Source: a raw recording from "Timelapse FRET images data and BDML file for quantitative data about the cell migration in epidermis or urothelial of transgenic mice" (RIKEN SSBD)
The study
The authors use intravital two-photon imaging to compare cell movement in ear epidermis and bladder urothelium of anaesthetised adult mice expressing the ERK FRET sensor EKAREV, in unwounded or wounded tissue, some with a MEK inhibitor.

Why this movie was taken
It is one of several recordings of laser-wounded urothelium with the MEK inhibitor PD0325901; others have no drug. The sensor is cytoplasmic (EKAREV-NES), so nuclei look dark. Grey is the CFP channel alone, not a ratio, so brightness does not report ERK activity. A square of about 100 µm a side was ablated between frames 8 and 9 (42-48 min, inferred from the images). The drug (5 mg/kg) was injected intravenously during imaging at an unknown frame; the protocol implies about 3 h after wounding, unconfirmed here. 93 frames, about 6 min apart, 0 to 550 min; frames 11, 12 and 14 are black (missing). 0.71 µm/pixel, field about 364 µm wide. Each frame is one optical plane; focus varies, so layer and brightness can change for optical reasons. Frames are not aligned, so whole-field jumps can be animal or stage motion.

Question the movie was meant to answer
How do urothelial cells around a laser wound move and change shape over time, and does this differ after MEK inhibition?

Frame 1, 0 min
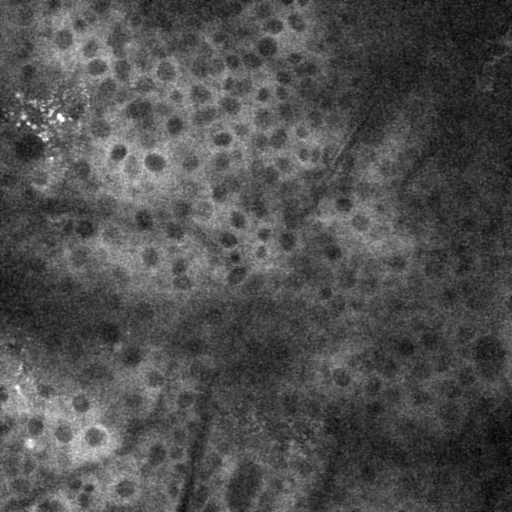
The urothelium lines the bladder as a thin, stretchable barrier: large, often polyploid umbrella cells face the urine, with smaller intermediate cells and a basal layer on the basement membrane beneath. It normally turns over very slowly but can repair quickly after injury. In other wounded epithelia, EGFR-Ras-MEK-ERK signalling spreads outward from the damage and helps surrounding cells move collectively toward it, partly by controlling actomyosin contraction. This experiment will ablate a patch of cells and, later, block MEK, asking whether closure movement depends on ERK activity.

At this point the epithelium is intact, and under the protocol the drug should not yet be present. Cells form a continuous sheet, their sensor-filled cytoplasm surrounding round, sensor-excluded nuclei, with no gap and no shared elongation or orientation of nuclei. Most nuclei are roughly 8-14 µm across, probably those of intermediate or basal cells. A few larger dark ovals could be umbrella-cell nuclei, but spaces or folds are also possible. The dim bands and linear creases probably mark where the folded bladder wall leaves the optical plane, rather than missing cells. The clustered bright granules may be autofluorescent lysosomal material. Movement cannot be judged from one frame, so this serves as the structural baseline.

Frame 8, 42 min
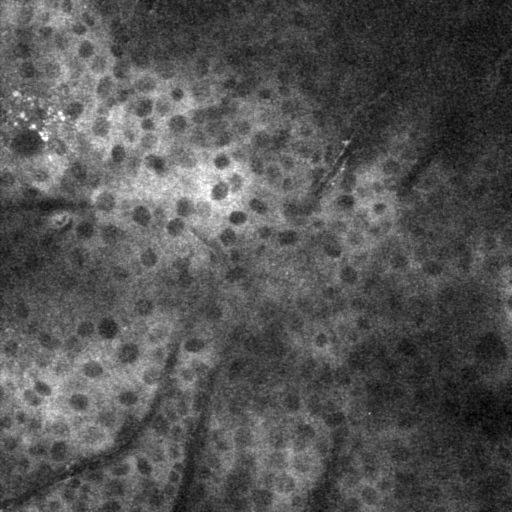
The unwounded urothelium is holding still: its cells keep their places and neighbours for 42 minutes, as expected of a slowly renewing barrier whose cells are tightly joined. Nuclei that can be followed throughout, including a pair about 23 µm apart with a bright body between them, end within a few micrometres of where they began. They show no shared direction of travel or lasting elongation. The pair could belong to one binucleate umbrella cell, since such cells are common in this layer, but no cell borders are visible to confirm it.

Most of the apparent turnover of nuclei reflects the plane shifting between layers of a folded wall. Nuclei now appear within formerly dim tissue, supporting the earlier view that cells there were out of plane, not missing. One granule cluster brightens, fades and returns, so it probably occupies a particular depth, perhaps superficial cells rich in lysosomes, and is not evidence of secretion or stress.

No ablation gap is present yet, so this is the resting baseline for movement after wounding.

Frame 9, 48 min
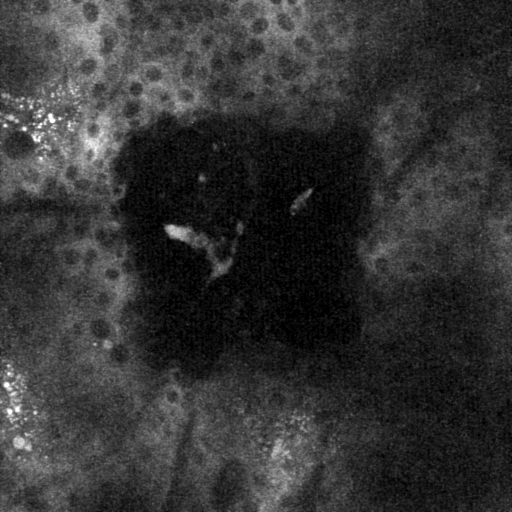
The laser has destroyed or emptied the cells in a sharply bounded square of urothelium: sensor-filled cytoplasm and nuclear outlines are gone there, while nuclei remain visible close to its edges. Heat and plasma damage probably ruptured membranes and released the sensor. Bleaching alone would also darken the area, so cell death is inferred.

The dark zone measures about 170 µm across, well beyond the stated 100 µm. Its fairly straight sides suggest it mostly follows the laser scan, rather than opening by tissue recoil. Traceable nuclei to its left shift about 5 µm outward, but so does a distant landmark, suggesting whole-tissue drift.

Bright, branched and spindle-shaped bodies remain inside, near former creases. They may be coagulated cell remnants, or stromal cells beneath. The extra granules at the periphery probably reflect a shifted plane.

Bordering cells show no clear stretching toward the gap yet. The drug should still be absent, so this is the starting point for closure.

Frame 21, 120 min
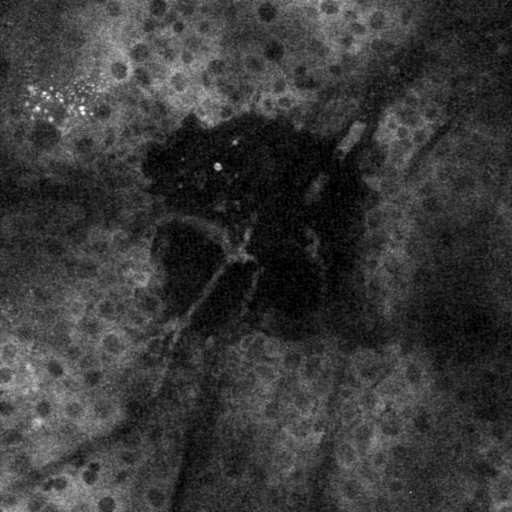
The surrounding urothelium has begun closing the wound, advancing as a sheet over a nearly stationary bed. Structures inside the gap keep their spacing to within a few micrometres, so the bed is not shrinking. Against it, the left and right margins each move in roughly 10 µm over 72 minutes and the upper margin about 7 µm, so the gap narrows from about 175 to 155 µm. A large dark oval some 75 µm behind the left edge also moves about 6-9 µm toward the bed, suggesting that cells well behind the front travel with it. The margin is now scalloped, probably because edge cells advance unevenly, though a plane shift across a sloping edge could contribute.

The bright bodies now form branching strands that run beyond the gap beneath the epithelium. This favours suburothelial stroma or capillaries over the coagulated remnants I suggested earlier.

MEK should still be uninhibited, making this probably the pre-drug closure rate. In epidermis, waves of ERK activity drive such following, but no such wave was found at urothelial wounds, where the sheet can glide over the tissue beneath (PMC7383902). The movement here fits gliding, without showing what pulls or pushes it.

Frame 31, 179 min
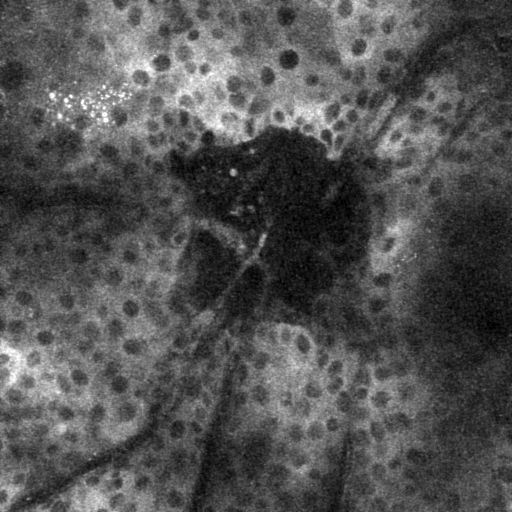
The urothelium keeps closing in on the wound from several sides, probably still before MEK inhibition if the drug followed the protocol. Measured against structures in the bed, the left and upper margins each advance by about 8-10 µm and the right by about 7 µm, so the gap narrows from roughly 155 to 140 µm, at about the earlier pace. The granule-rich cells and large dark oval behind the left edge also gain about 5-6 µm on the bed, supporting sheet movement rather than edge cells detaching. On the upper side, nuclei near the wound gain about 4 µm and those farther back about 2 µm, so following weakens with distance there.

Small nuclei now lie right up to the upper margin, which has smoothed into an arc, while the lower tissue presents a rounded lobe. The arc could reflect tension along the edge and the lobe crawling cells, but neither actin nor protrusions are visible. The stromal strands fade as nuclei sharpen, indicating a plane shifted into the epithelium; this may exaggerate the changed outline and apparent crowding.

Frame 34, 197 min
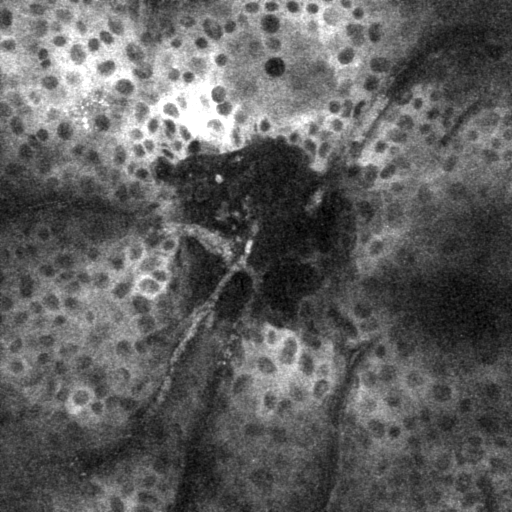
The urothelium is still closing in on the wound. Most of what moves over these 18 minutes is the wounded wall as a whole: bed granules, nuclei at the upper margin, the lower lobe and a distant large nucleus all shift by about 10 µm sideways and 5 µm along the field, which is tissue or stage drift. With that drift removed, the upper arc gains about 4 µm on the bed in steady steps, and nuclei within about 100 µm of the wound move in by a little over 1 µm on average. That is at least the earlier pace, so there is no sign of slowing.

The small nuclei behind the upper-left margin keep their neighbours, including the dark one at the edge, so these cells hold together without rearranging. A few look elongated; taken together, elongated nuclei near the wound show at most a weak tendency to point at it.

The plane has moved toward the stroma: the granules behind the left edge dim, small nuclei sharpen, and the stromal strand can be traced far beneath the lower epithelium, supporting a suburothelial vessel or fibre. The newly bright-rimmed cells probably belong to this deeper layer. MEK is probably still uninhibited.

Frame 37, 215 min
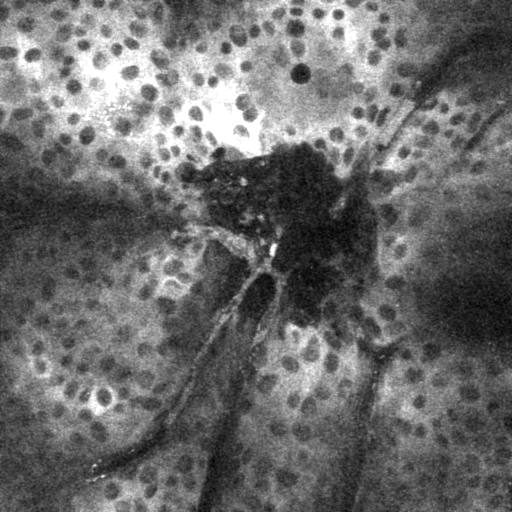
The urothelium is still closing, slowly and from all round. Over these 18 minutes most movement is drift: stromal strands, bed granules and surrounding nuclei all shift together by about 17 µm. Relative to the bed, the upper arc gains another 3-4 µm, the dark nucleus at the upper-left edge and the large nucleus some 50 µm farther back each advance by roughly 2-3 µm, and the lower lobe gains 1-2 µm. Single nuclei on the left and right show too little to judge one by one, but as groups they too move in by about 1 µm. This shared gain supports movement of a connected sheet.

The small upper-left cells again keep their neighbours, with no visible division or edge cell breaking away. A second stromal branch sharpens beneath the lower tissue, and more rimmed cells appear at left, probably because the plane has shifted locally.

If the protocol was followed, injection falls near 228 min, so this probably belongs to the pre-drug baseline: nuclei near the wound close in by only about 3-4 µm/h while the upper edge itself runs faster. Later nuclear movement has to be judged against that modest rate.

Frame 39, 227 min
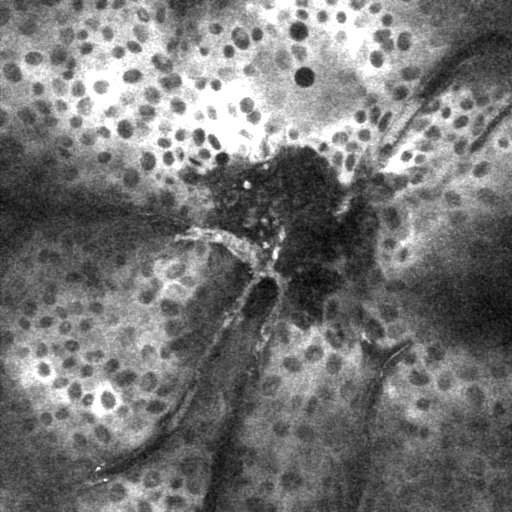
The urothelium makes no closure clearly above measurement error in these 12 minutes. Most of the displacement is shared: bed granules and the surrounding nuclei shift by up to about 7 µm at 221 min, then partly return, so the bladder or stage moved. Against the bed, the dark nucleus at the upper-left edge and nuclei in the lower lobe gain at most about 2 µm. The large nucleus about 55 µm farther back gains nothing clear, so this interval does not strengthen the case for cells there following the front.

The small upper-left cells again keep their order. A slit-like nucleus and an elongated neighbour persist in all three frames, both slanting toward the gap. These cells may be stretched or squeezed near the margin, but nuclei cut edge-on would look similar. The faded granules and newly sharp nuclei mean a changed plane, not new cells.

The protocol would place injection near now, but no frame confirms it, and no drug response is identifiable.

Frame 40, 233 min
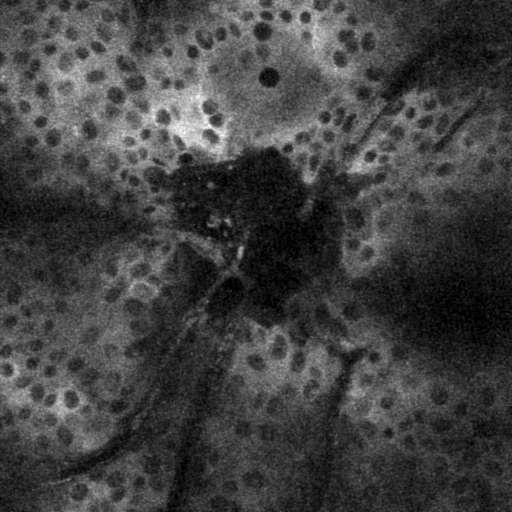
The urothelium shows no separate closure movement in these 6 minutes; the wounded wall is carried sideways as a unit by about 26 µm. The dark nucleus at the upper-left edge, the large nucleus behind it, nuclei beside the right margin and granules in the bed shift together to within about 2 µm. The lower lobe's extra 2-4 µm toward the gap is partly shared by nearby bed structures, so it is not clear advance.

Sensor signal falls to less than half across the whole tissue at once, while nuclei stay in focus, so the cause is probably lower laser power or poorer optical coupling rather than a changed layer, and it does not report MEK inhibition. Someone adjusting the microscope or handling the mouse for injection, due about now under the protocol, could explain both the jump and the dimming, but earlier jumps caution against dating the drug from this.

The large nucleus, about 15 µm across, lies in a broad, evenly filled expanse some 80-90 µm wide, ringed by smaller nuclei. This is probably an umbrella cell reaching close to the upper margin, so large superficial cells may help form that edge. Small marginal cells keep their neighbours.

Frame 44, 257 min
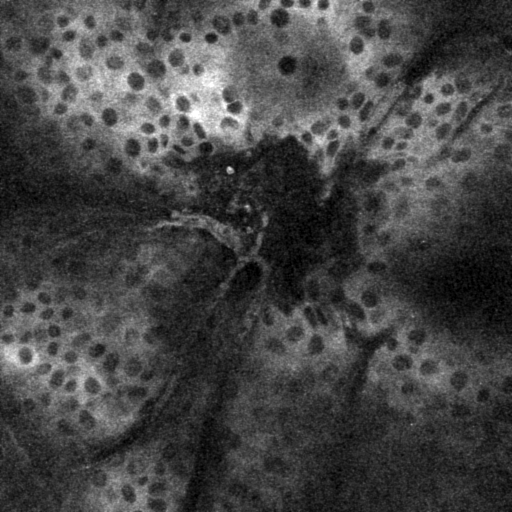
The urothelial sheet is still advancing slowly, most clearly from above and from the right. Over 24 minutes nuclei near the wound move in by about 1 µm on average, roughly 1.5 µm on the right and 1 µm above, while the wall drifts about 16 µm as a unit. The dark nucleus at the upper-left edge gains about 3 µm on the nearest bed granule in small, same-direction steps, but nearer 1 µm on the stromal strand, so that granule may not be perfectly fixed. The large, probable umbrella-cell nucleus follows by about 1 µm. The edge of the upper arc itself holds its place, so cells come up behind it without carrying it forward.

Marginal cells keep their neighbours, with no breakaway or division. Two narrow nuclei now visible in the lower edge point into the gap, and elongated nuclei around the wound as a group now lean toward it, as in cells stretching inward, though newly focused layers contribute. To the left, nuclei fade as the textured, branching strand sharpens, so the plane has entered stroma there; cells have not retreated.

If injection followed the protocol, MEK inhibition may be starting. No slowing is detectable, but 24 minutes is too short to exclude a delayed effect.

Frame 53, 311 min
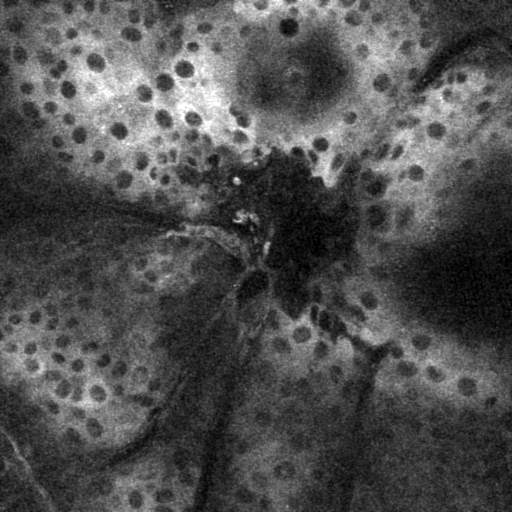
The urothelium is still closing the wound from all round, with no arrest. Over 54 minutes a tongue of cells in the upper margin pushes its tip about 5 µm farther over the bed, and the round nucleus behind it gains 4-5 µm. A large nucleus in the lower lobe gains about 6 µm, nuclei beside the right margin 2-3 µm, and several beside the left margin 3-4 µm. The dark nucleus at the upper-left edge gains under 2 µm, so the advance is uneven along the edge. Focus has also shifted, so edge outlines are less reliable than nuclei.

The probable umbrella-cell nucleus follows too, by about 3 µm. It fades to a faint ring at 299 min, is sharp again at 305 min and dims once more by 311 min, while the tissue around it darkens. Such flicker means a plane passing in and out of the cell toward the lumen. A dark wedge also spreads beyond the right-hand cells, becoming darker than the stroma; it is probably urine-filled lumen, met as the folded wall tilts.

Under the protocol, PD0325901 would have been present for up to about 80 minutes. Continued movement could mean incomplete inhibition, a delayed effect or ERK-independent crawling or tension; the CFP image cannot distinguish them.

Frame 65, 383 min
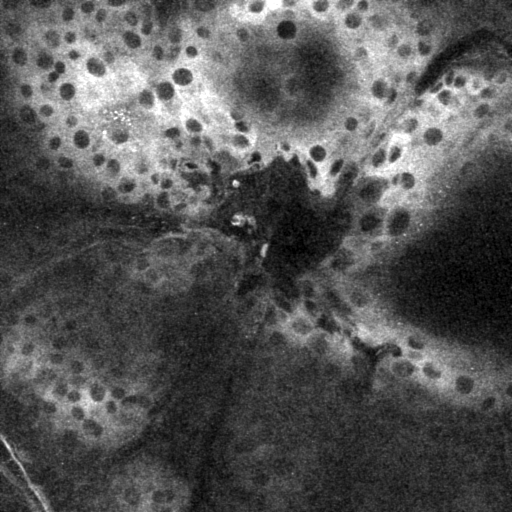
The urothelium is still closing the wound, at about 10 µm/h between its upper and lower margins, with no slowing of those edges under presumed MEK inhibition. The round nucleus behind the upper tongue gains about 5 µm on the bed, gradually, and the tip about 6 µm. A lower-lobe nucleus gains roughly 8 µm, and nuclei farther along the lower sheet 3-4 µm. Right-margin cells also advance, mostly by 2-4 µm. Sensor-filled tissue fills the lower-right corner, but the stromal strands fade too, so a changed plane exaggerates that gain.

Two narrow nuclei, one on each flank of the tongue, persist as it advances. With those seen earlier at the lower edge, they strengthen the case for cells stretching into the gap, possibly by crawling; protrusions cannot be resolved.

The probable umbrella-cell nucleus briefly returns sharp at 323 min, then blurs again, as the plane moves through the cell.

If injected on schedule, PD0325901 has been present for about 155 minutes. Closure may therefore be largely ERK-independent, which fits other work: urothelium can glide over the tissue beneath, and no ERK wave was seen at its wounds (PMC7383902). Dosing and ERK activity remain unconfirmed here.

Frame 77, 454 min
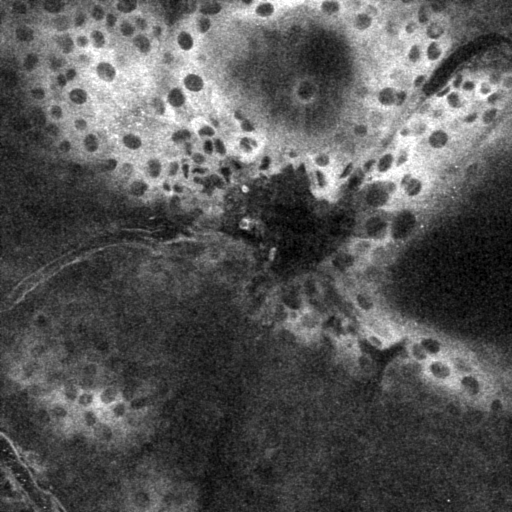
The urothelium is still drawing in around the wound, by a similar small amount on every side. Over 71 minutes the wall drifts about 7 µm as a unit. Against the bed, nuclei near the wound gain about 2 µm on the left, upper and lower sides and nearly 3 µm on the right, including several well behind the edge, consistent with connected-sheet movement. The upper margin left of the tongue advances about 4 µm, while the tongue's tip gains only about 2 µm, so its neighbours are catching up with it. The dark opening shrinks by nearly half, more than the nuclei alone would give, probably partly because the plane has changed.

The small cells behind the upper-left edge look packed, but about as many nuclei lie in that patch as before, so crowding is not shown. Nuclei around the wound are more often narrow. The probable umbrella-cell nucleus again sharpens, so the cell persists, and it lies a few micrometres nearer the wound than before.

Tongue advance looks slower than before, which could reflect delayed MEK inhibition, a bed obstacle or the cells around it closing up; without an ERK readout here, the drug cannot be credited.

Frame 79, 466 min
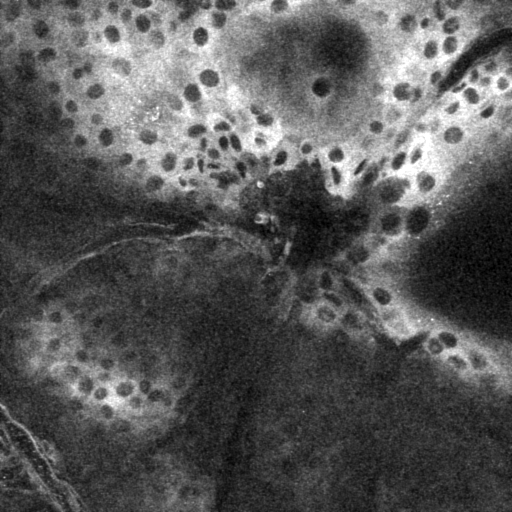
The urothelium shows no closure beyond measurement error in these 12 minutes. The wounded wall stays nearly still until 460 min, then the bed granules, tongue nuclei, right-margin nuclei and lower sheet all shift together by about 11-12 µm. With that drift removed, the nuclei move about 2 µm or less against the bed, without a consistent inward direction. The earlier pace would predict only about 2 µm of narrowing, so this neither shows arrest nor tests the delayed slowing suggested for the tongue.

Edge cells hold together: the tongue keeps its round and narrow nuclei in order, and no marginal cell visibly divides or breaks away.

The plane has changed with the drift. The probable umbrella-cell nucleus loses its bright rim and becomes evenly dark, again showing that this cell persists. The stromal strand sharpens as far as the bright bodies in the bed, strengthening the case for suburothelial tissue there. Extra nuclei in the lower lobe and lower-left patch have probably come into focus, rather than arrived by migration or division.

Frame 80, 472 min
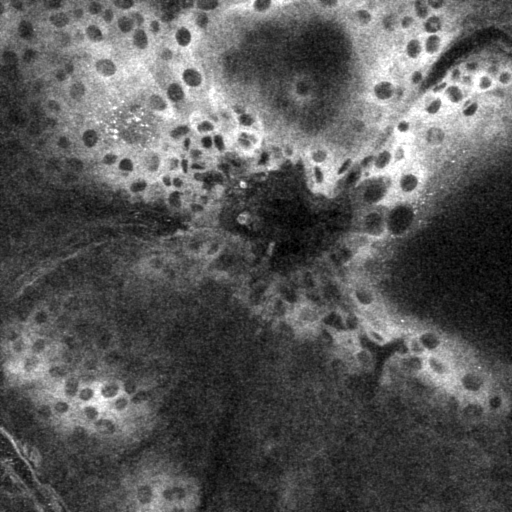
The urothelium makes no measurable closure in these 6 minutes, when the earlier pace predicts only about 1 µm. Bed granules, tongue nuclei, right-margin nuclei and lower-sheet nuclei all move sideways together by about 12 µm, keeping their relative positions to within roughly 1 µm. The marginal cells therefore hold their arrangement while the wall is displaced.

The plane has probably shifted toward the lumen. Stromal strands fade, superficial granules sharpen, and epithelial nuclei appear where the strand had run below the gap. These cells cannot have migrated there this fast, so epithelium probably already lay on the luminal side of the strand, and single planes may overstate the opening. The probable umbrella-cell nucleus shrinks to a small disc with a sensor-filled rim as darkness widens around it, as expected if it bulges into the lumen.

One rounded, bright cell behind the upper-left edge now shows several dark patches instead of one cup-shaped nucleus. Vacuoles, a lobed or dying nucleus, or a different section could explain this; division is not shown.

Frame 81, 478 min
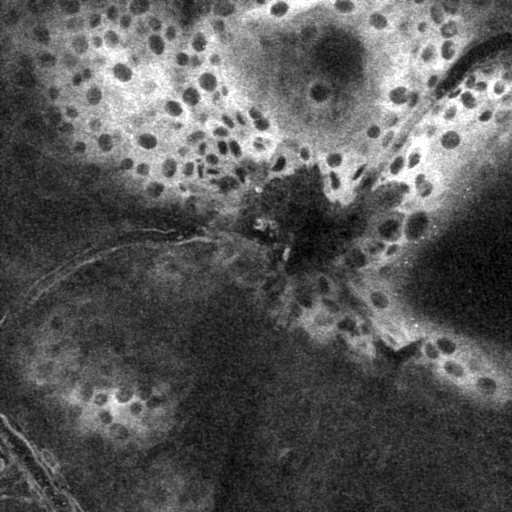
The urothelium makes no measurable closure in these 6 minutes, when the earlier pace predicts only about 1 µm. The wall again slides as a unit, by about 12 µm: bed granules, tongue nuclei, right-margin nuclei and lower-sheet nuclei keep their spacing to within 1-2 µm. This says nothing about MEK dependence.

The plane has moved back toward stroma: superficial granules behind the left edge vanish, and the probable umbrella-cell nucleus returns as a full dark disc within sensor-filled cytoplasm, supporting the bulging-cell reading. The small nuclei newly visible along the right margin probably came into focus too. The strand resolves into two roughly parallel lines about 10-14 µm apart, and a rounded, nucleus-like profile abuts a similar pair in the lower-left corner. This favours small-vessel walls over a single fibre.

The rounded bright cell behind the upper-left edge keeps its place and still shows several dark patches. A vacuolated cell or fragmented nucleus therefore looks likelier than a one-frame artefact, but death is not established.

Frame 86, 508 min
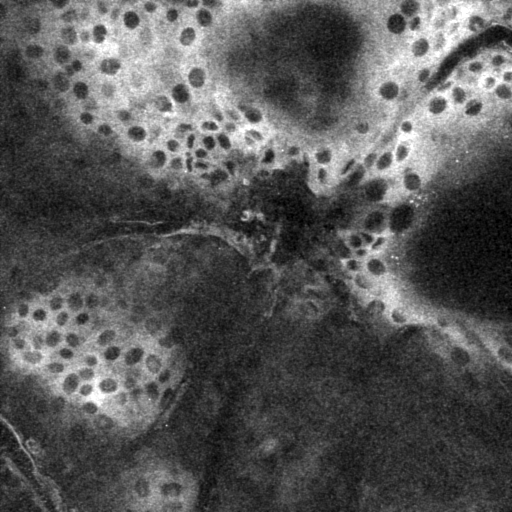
The urothelium is still drawing slowly inward, about 280 minutes after injection if the protocol was followed. The wall drifts about 10 µm as a unit, while nuclei near the wound gain roughly 1 µm on the bed from every side that can be followed. The tongue's round nucleus gains 2-3 µm, and the gap from it to the large right-margin nucleus shortens by about 4 µm, partly together with a focal shift. Slow tightening is therefore likelier than arrest, without showing ERK independence.

The wall has also tilted or flexed. The lower lobe's nuclei give way to curled, stroma-like profiles, while the lower-left epithelium shows many more nuclei and the probable umbrella-cell nucleus, after gaining about 2 µm toward the wound, disappears at 508 min. One uniform focus change cannot explain these opposite shifts, so neither cell retreat nor loss is implied, and earlier lobe gains deserve less weight. The small, crowded right-margin nuclei seen from 490-496 min appear too fast for migration, so they probably belong to epithelium already there.

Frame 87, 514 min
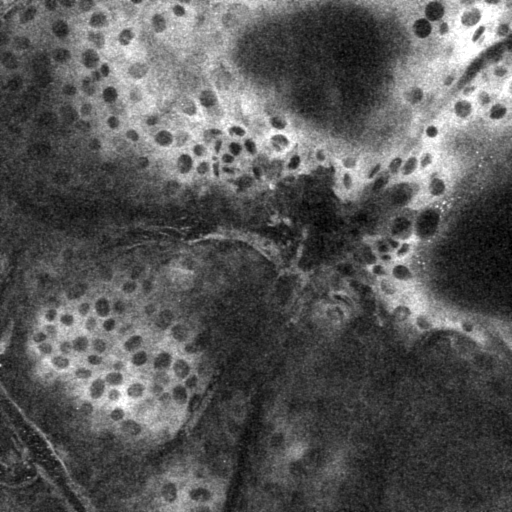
The urothelium makes no closure clearly above error in these 6 minutes; the wall is carried sideways by about 19 µm as a unit. Bed granules, right-margin nuclei, the lower-left patch and cells far behind the front keep their spacing to within about 2 µm. The tongue's nuclei gain up to 2 µm on the bed, the right inward direction but no more than error, and its cells keep their order. This tests nothing about MEK inhibition.

The rounded bright cell behind the upper-left edge now holds one round dark body crossed by faint sensor-filled bands. One indented nucleus or a vacuole would explain this, so fragmentation looks less likely than I suggested.

In the lower-left corner, the paired lines now bound a dark, speckled channel about 15 µm wide, strengthening the small-vessel reading, though no flow is shown. Above the wound, darkness spreads evenly where the umbrella cell bulged, probably because the plane has passed into the lumen, so cell loss is not implied.

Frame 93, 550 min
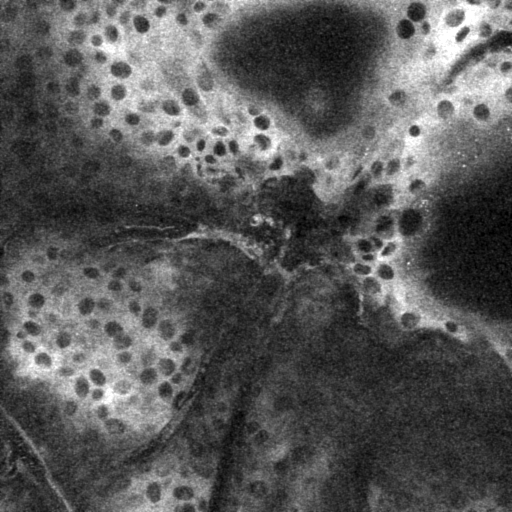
The urothelium makes no measurable closure in these 36 minutes, and the wound is still open at the end, with a dark opening roughly 60 µm across in this plane. The wall slides about 12 µm as a unit, while tongue nuclei, right-margin nuclei and bed structures keep their spacing to within about 2 µm. The pace at 478-508 min would predict a few micrometres of tightening, so this is the first late interval that hints at real slowing. That could be a delayed effect of MEK inhibition (about 320 minutes after injection, if on schedule), lost tension, obstruction or anaesthesia; this recording alone cannot credit the drug.

Marginal cells still keep their neighbours. The rounded bright cell alternates between one dark indented nucleus and a mottled one as focus shifts, so a single intact nucleus now looks likelier than fragmentation. The small ring- or C-shaped body in the bed beside the probable vessel has kept nearly the same place since the first hour and a half, so it is more likely debris or a resident stromal cell than a crawling leukocyte. Lower nuclei and the luminal darkness come and go with focus, implying neither migration nor loss.

